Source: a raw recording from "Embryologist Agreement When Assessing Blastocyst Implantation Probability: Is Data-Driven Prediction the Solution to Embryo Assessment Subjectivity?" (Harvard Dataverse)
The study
Embryologists and a model graded videos of human IVF embryos for implantation probability, to examine how far such assessments agree. Each video shows one embryo in a microwell. There are no treatment or control groups, and this embryo's grade and outcome are not given.

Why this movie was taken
It is one recording of the collection, not chosen for any particular event, and may be uneventful. One living human embryo is filmed in a round culture microwell of a time-lapse incubator (EmbryoScope-type, inferred). Grey is label-free transmitted light at one focal plane; there is no fluorescent marker. The large ring is the well wall. 478 frames, about 15 min apart, from 0.7 h to 119.9 h on the instrument's clock (zero not stated; inferred: insemination); frame 100 = 25.4 h, 200 = 50.5 h, 300 = 75.4 h, 400 = 100.5 h. No stimulus is recorded; insemination method and culture conditions are unknown. Pixel size is unknown. The 604 source frames were resampled to even steps, so a few repeat; a final part with no embryo in view was cut. Corner labels are blanked and frames are not registered; abrupt whole-field changes of position, focus or brightness are probably from the instrument or handling.

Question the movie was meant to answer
What visible changes does this embryo undergo during culture, and when does each occur?

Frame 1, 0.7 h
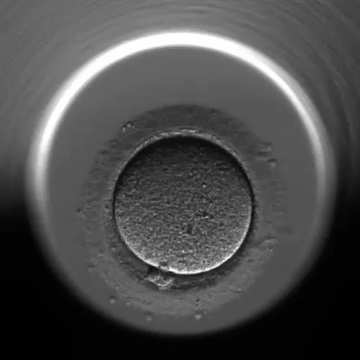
A single human egg, probably just inseminated, sits inside its zona pellucida, the glycoprotein coat that will hold its daughter cells together through cleavage. The cell is round and undivided, with finely granular cytoplasm that fills most of the coat. A small, lumpy body lies against its surface in the narrow perivitelline space. This is most likely the first polar body, partly fragmented, which would mean the egg had reached metaphase II. No pronuclei are visible, as expected at 0.7 h if the clock starts at insemination. The surrounding cumulus cells are almost entirely gone, which favours sperm injection over conventional insemination, though the frame cannot prove it.

In human eggs generally, sperm-triggered calcium oscillations restart meiosis. A second polar body leaves within hours, then two pronuclei form and later break down before the first cleavage at about a day. Maternal stores run the early divisions until the embryonic genome takes over around the four- to eight-cell stage. Compaction and a fluid-filled blastocyst, with inner cell mass and trophectoderm, normally follow by day five.

The recording asks which of these steps this embryo completes, and when. Fertilisation itself is not yet demonstrated here.

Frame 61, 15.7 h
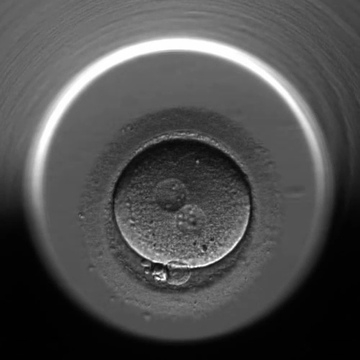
The egg has resumed meiosis and become a zygote. Between 3.4 and 3.7 h a clear patch forms in the cortex next to the lumpy first polar body and a smooth, lens-shaped second polar body is pushed out there, rounding up by about 8 h. The egg thereby discards one set of maternal chromatids. This supports the earlier reading of a metaphase II egg.

Two pronuclei are hinted at from about 9 h, faintly outlined by 10.7 h and distinct by 13.2 h, as nuclear envelopes enclose decondensed chromatin. They now touch near the cell centre, and both contain nucleolar precursor bodies, clustered in the one nearer the polar bodies. That one is probably maternal, though position alone cannot prove it. Two pronuclei plus a second polar body are the standard signs of normal fertilisation, which was undemonstrated at 0.7 h.

In human zygotes, microtubules from the sperm-derived centrosome and dynein bring the pronuclei together, and DNA replicates within them. Neither the motors nor replication can be seen here. The membranes remain separate and no cleavage has begun.

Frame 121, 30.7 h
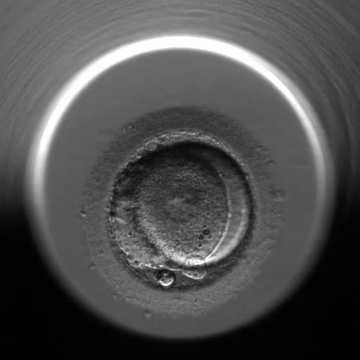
The zygote has completed its first mitosis and is now probably a two-cell embryo. Both pronuclei are still outlined at 21.2 h and gone by 21.7 h, leaving uniformly granular cytoplasm. Their envelopes have therefore broken down, letting the parental chromosomes join a spindle. In bovine zygotes, and possibly human ones, the two genomes begin on adjacent separate spindles (PMC8563290); none is visible here.

Cytokinesis follows about two hours later. The cell is round at 23.4 h, notched at 23.7 h, and by 23.9 h a deep, curved furrow divides it in two, presumably drawn in by an actomyosin ring. From 23.9 to 25.2 h small rounded bodies and ruffled membrane line the cleft, probably blebs or fragments shed at the furrow, and the polar bodies are displaced. The sisters then slide over each other until they lie stacked along the viewing axis. The crescent and granular margin flanking the sharp cell are therefore probably its sister, with some fragments.

The arrangement changes little from 28.2 to 30.7 h, consistent with a long second cell cycle. The faint central patch, briefly ring-like near 26.5 h, may be a re-formed nucleus, but has no lasting clear envelope.

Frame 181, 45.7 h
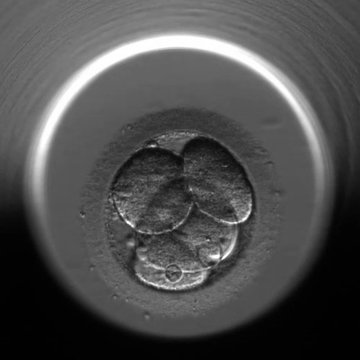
The embryo completes its second round of cleavage, rests for about ten hours at what is probably the four-cell stage, and has just begun the third round. The faint central patch is lost by 32.9 h, consistent with nuclear envelope breakdown if it was a nucleus. A furrow indents at 34.2 h and is a deep cleft by 34.4 h. A second notch opens at 34.9 h and by 35.4 h separates two cells, with a rounded third overlapping them. The sisters thus probably divided within about an hour of each other.

The rounded cell is about 0.63 of the zygote's diameter, as a quarter of its volume predicts, and its two neighbours are no larger. This leaves volume for a fourth cell, whose outline edges the rounded one. From 38.2 to 45.2 h the arrangement barely changes, as in interphase.

At 45.4 h, a furrow appears within 15 minutes and splits one of the two stacked cells, while its partner's contour runs unbroken across the gap. The embryo therefore probably has five cells at 45.7 h. Two small round bodies remain beside them, probably polar bodies, though one may be a fragment.

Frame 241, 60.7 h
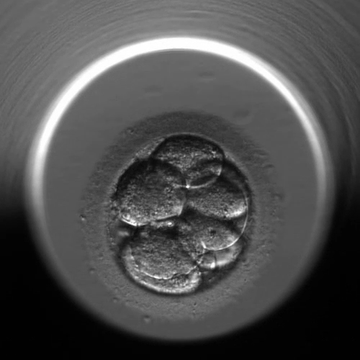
The embryo completes its third round of cleavage and is now probably at the eight-cell stage. After the division at 45.4 h, one of the two large sharply outlined blastomeres divides between 46.4 and 47.2 h. The still undivided stacked cell follows by about 47.9 h, when a notch parts the two sides of that mass. The other large blastomere keeps its full outline until 48.9 h. By 49.2 h it has split into a rounded cell at the embryo's edge and a partner behind it. The four divisions are thus staggered over about four hours, which supports a four-cell embryo before 45.4 h. Stacking keeps the count approximate.

From 50.7 to 60.7 h the arrangement barely changes, as in a long interphase. Total volume is not growing: cleavage partitions existing cytoplasm into smaller cells. In human embryos, the major wave of genome activation occurs around this stage; it cannot be seen here. Clefts and rounded borders remain distinct, so compaction is not evident. A small granular clump between two of the blastomeres is probably fragments, visible from 48.2 h.

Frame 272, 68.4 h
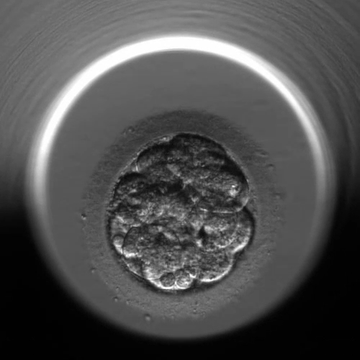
The embryo runs through its fourth round of cleavage and probably now has between twelve and sixteen cells. Blastomeres still look interphase-like at 61.9 h. By 63.2 h the lower cell beneath the large left-hand blastomere has given way to two separate lobes, probably daughters. The large upper-left blastomere is replaced by smaller contours by 64.7 h, its right-hand neighbour by 65.9 h, and the topmost cell changes last, between 67.2 and 68.4 h. The divisions thus spread over about five hours, staggered from cell to cell, after a long interphase that supports the seven- to eight-cell reading.

By 68.4 h internal borders are hard to trace. Stacked small cells alone could do this, but early compaction, in which E-cadherin adhesion and cortical actomyosin tension flatten cells together, may be starting. The outline is still scalloped, so compaction is not complete. Small round bodies at the lower edge are probably polar bodies or fragments.

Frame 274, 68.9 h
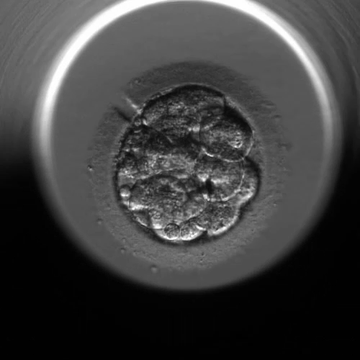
The zona pellucida now has a narrow channel through its full thickness, beside the upper-left blastomeres, where it was intact at 68.4 h. The straight, parallel walls, the sudden appearance and the shift of the whole well together point to an operator, probably laser-assisted hatching on day three. A laser pulse would melt the zona glycoproteins locally. No procedure is recorded, so this is inferred. An embryo hatching by itself would normally first expand as a blastocyst and thin its coat, and neither has happened here.

The blastomeres next to the opening keep their outlines and show no lysis, and nothing has escaped. A small round body sits at the channel's inner mouth, probably a fragment. No cell loss is evident, so a biopsy is not supported.

Cell borders and clefts are clearer than at 68.4 h, especially in the rounded cell at upper right. This weakens the suggestion of early compaction, although a change of focus or orientation during handling could contribute. The opening could later give a blastocyst an easier exit.

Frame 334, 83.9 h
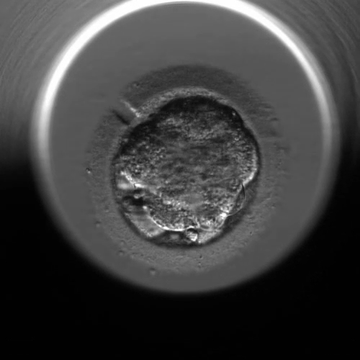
The embryo compacts into a morula. Between 68.9 and 73.9 h the blastomeres lose their rounded borders and deep clefts. By 76.4 h they form one granular mass with a nearly continuous outline, drawn away from the zona along its lower side. In human embryos, cortical actomyosin contractility drives this, with E-cadherin holding neighbours together. Neither is visible here, but the tighter packing fits. Cells can no longer be counted, so further divisions would be hidden.

The surface then partly loosens and tightens again. A notch opens by 77.7 h. Between 81.7 and 82.4 h a granular, cell-sized lobe beside it lifts off until a deep cleft nearly isolates it, and by 83.4 h it has been drawn back into the mass. Such decompaction and recompaction is common: 60% of human morulae did it at least once (PMC9883889). A division at the surface could also have raised the lobe.

Pale, thin-walled projections appear at the lower margin, one by 79.4 h and several by 83.9 h. They may be early fluid-filled outer cells or blebs, or membranes of excluded cells or fragments. No clear blastocoel has formed, so cavitation is not yet established. The channel through the zona persists, with no cells passing through.

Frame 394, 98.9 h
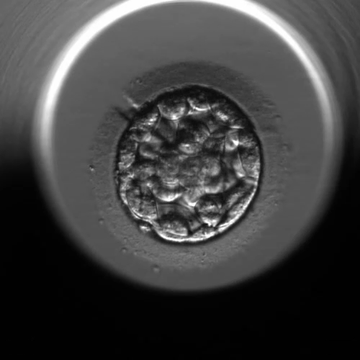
The morula seals its surface and begins to cavitate, becoming an early blastocyst. Until 91.4 h it stays one compact granular mass; a lobe raised at 86.4 h is gone by 88.9 h. Most pale projections also vanish by 88.9 h without any cavity forming, so they were more likely transient blebs or membranes than early fluid-filled outer cells.

Cell borders reappear inside by 93.9 h, from first fluid between cells or brief loosening. Clear gaps separate cells at 96.4 h, and by 98.9 h wide spaces lie between a rim of outer cells, presumptive trophectoderm, and inner cells. The embryo has swollen to nearly fill the zona, pinning a small excluded body against it. In mammalian embryos generally, Na⁺/K⁺-ATPase draws water in behind tight junctions; in mouse, many microlumens coarsen into one blastocoel. The scattered gaps fit this, though one focal plane cannot show whether they connect. No compact inner cell mass is distinguishable, the zona is not obviously thinned, and no cell has left through the channel.

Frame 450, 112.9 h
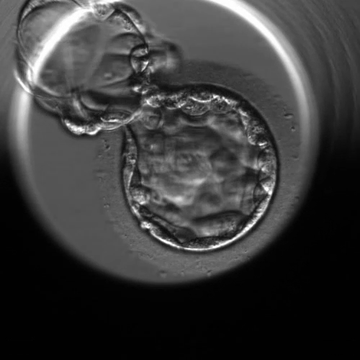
The blastocyst is hatching through the channel made on day three. A bulge enters the channel at 99.4 to 99.7 h and emerges as a small bleb by 99.9 h, ending the embryo's confinement within an hour. By 100.4 h it is a thin-walled vesicle, which reaches about 0.6 of the zygote's diameter by 103.7 h.

The vesicle then grows in steps broken by abrupt contractions. Its cross-section falls by about a third between 103.7 and 104.2 h, a quarter between 106.4 and 106.7 h, and less between 109.4 and 109.7 h, refilling each time. At 106.7 h the wall is thick and lumpy with rounded cells, which favours real collapse over a change of plane. Fluid could have leaked outward or been squeezed back through the neck.

Blastocoel pressure probably drives the herniation: trophectoderm pumps ions, water follows, and the wall bulges where the zona offers no resistance. Few cells are visible in the vesicle at first, then clusters crowd the neck and line its wall, so cells as well as fluid are passing out. The zona still looks thick elsewhere, unlike typical unassisted hatching.

Inside, the scattered gaps give way to a larger cavity edged by flatter outer cells, supporting coalescence into a blastocoel. Blurred central cells still hide any definite inner cell mass. Hatching is incomplete, with much of the embryo still inside.

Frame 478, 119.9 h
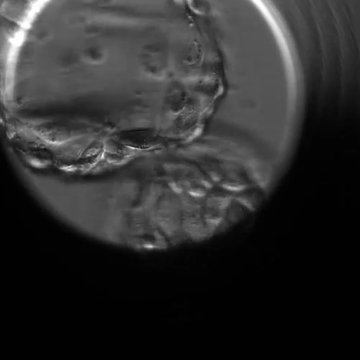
The blastocyst keeps hatching, and most of its visible volume now lies outside the zona. From 112.9 to 116.4 h the herniated vesicle, already beyond the well wall, extends farther past the field edge, while cells crowd the neck. This fits continued fluid pumping by the trophectoderm, with the stretched epithelium probably drawn through the channel as well.

Between 117.2 and 117.9 h the part still in the zona changes from a ring in cross-section to a face-on sheet of polygonal cells, while the well wall stays in place. By 118.9 h these cells look elongated and converge on the neck. The swelling vesicle has probably tilted this part, so the focal plane grazes the trophectoderm face-on. The elongation suggests tension toward the exit, though some emptying or collapse is possible. By 119.9 h the vesicle wall reaches farther over this part, whose cells are blurred.

A small granular clump in the vesicle from 114.2 to 116.4 h is of unknown identity; no inner cell mass is certain. The embryo ends as a hatching blastocyst; complete escape is not shown.

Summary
A human egg becomes a zygote, divides within a fixed volume, then turns its outer cells into a fluid-pumping epithelium. The second polar body is extruded between 3.4 and 3.7 h, and two pronuclei are distinct by 13.2 h. They disappear between 21.2 and 21.7 h, and the first cleavage furrow forms between 23.4 and 23.9 h. The second round, from 34.2 to 35.4 h, probably gives four cells. The third, staggered from 45.4 to 49.2 h, probably gives eight, and the fourth leaves twelve to sixteen by 68.4 h. A channel through the zona appears between 68.4 and 68.9 h, probably cut by laser. Blastomeres then compact into a morula by 76.4 h, presumably through cortical tension and cadherin adhesion, and its surface briefly loosens near 82 h. Gaps open between cells by 96.4 h and widen by 98.9 h as cavitation begins; trophectoderm ion transport probably draws in the water. From 99.7 h the blastocyst herniates through the channel, contracting and refilling several times. By 119.9 h most of its visible volume lies outside, but complete escape is not shown.

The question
The movie answers the question clearly for the sequence of stages and for many individual events, which the 15-minute spacing dates to within half an hour: second polar body, pronuclear breakdown, first furrow, the start of the second and third rounds, and hatching. Compaction and cavitation are gradual and dated only to within a few hours. Stacked cells in one focal plane leave the counts approximate, though blastomere sizes support four cells from about 35 h. An inner cell mass was never identified with confidence, and implantation potential cannot be read from these stages alone.

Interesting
1. The blastocyst herniates within an hour of its early cavitated stage at 98.9 h, about three hours after gaps first open, while the zona still looks thick. An artificial opening may let hatching start before the expansion and thinning usual in unassisted hatching. In one IVF programme that opened all zonae on day three, thinning and diameter could not be used to time expansion (PMC9883889). Another embryo in this collection, opened at a similar age, formed a large cavity and filled its zona before herniating at about 108 h, so an opening alone does not fix the timing. I am confident of the route, less of the cause. Comparing opened with intact zonae, using procedure records and cavity-volume measurements, would test it.

2. The herniated vesicle contracts abruptly three times, near 104, 106.7 and 109.7 h, losing roughly a third, a quarter and a seventh of its cross-section within half an hour or less, and refills each time. This could be leaks at epithelial junctions followed by resealing and pumping, or fluid squeezed back through the neck. Confidence that the shrinkage is real is moderate to high, because the wall thickens at 106.7 h; confidence in the cause is low. Multi-plane volume tracking with a fluid tracer, and ouabain to block the pump in donated embryos, would test it.

3. The compacted morula is restless. A cell-sized lobe nearly detaches at 82.4 h and is drawn back within about an hour, and pale projections appear by 79.4 h and mostly vanish by 88.9 h, before cavitation. The lobe fits the decompaction and recompaction seen in many human morulae (PMC9883889). The projections may be cortical blebs, or membranes of excluded cells or fragments. Confidence in their transience is moderate, in their identity low. Membrane and actin imaging with cell tracking could distinguish these.

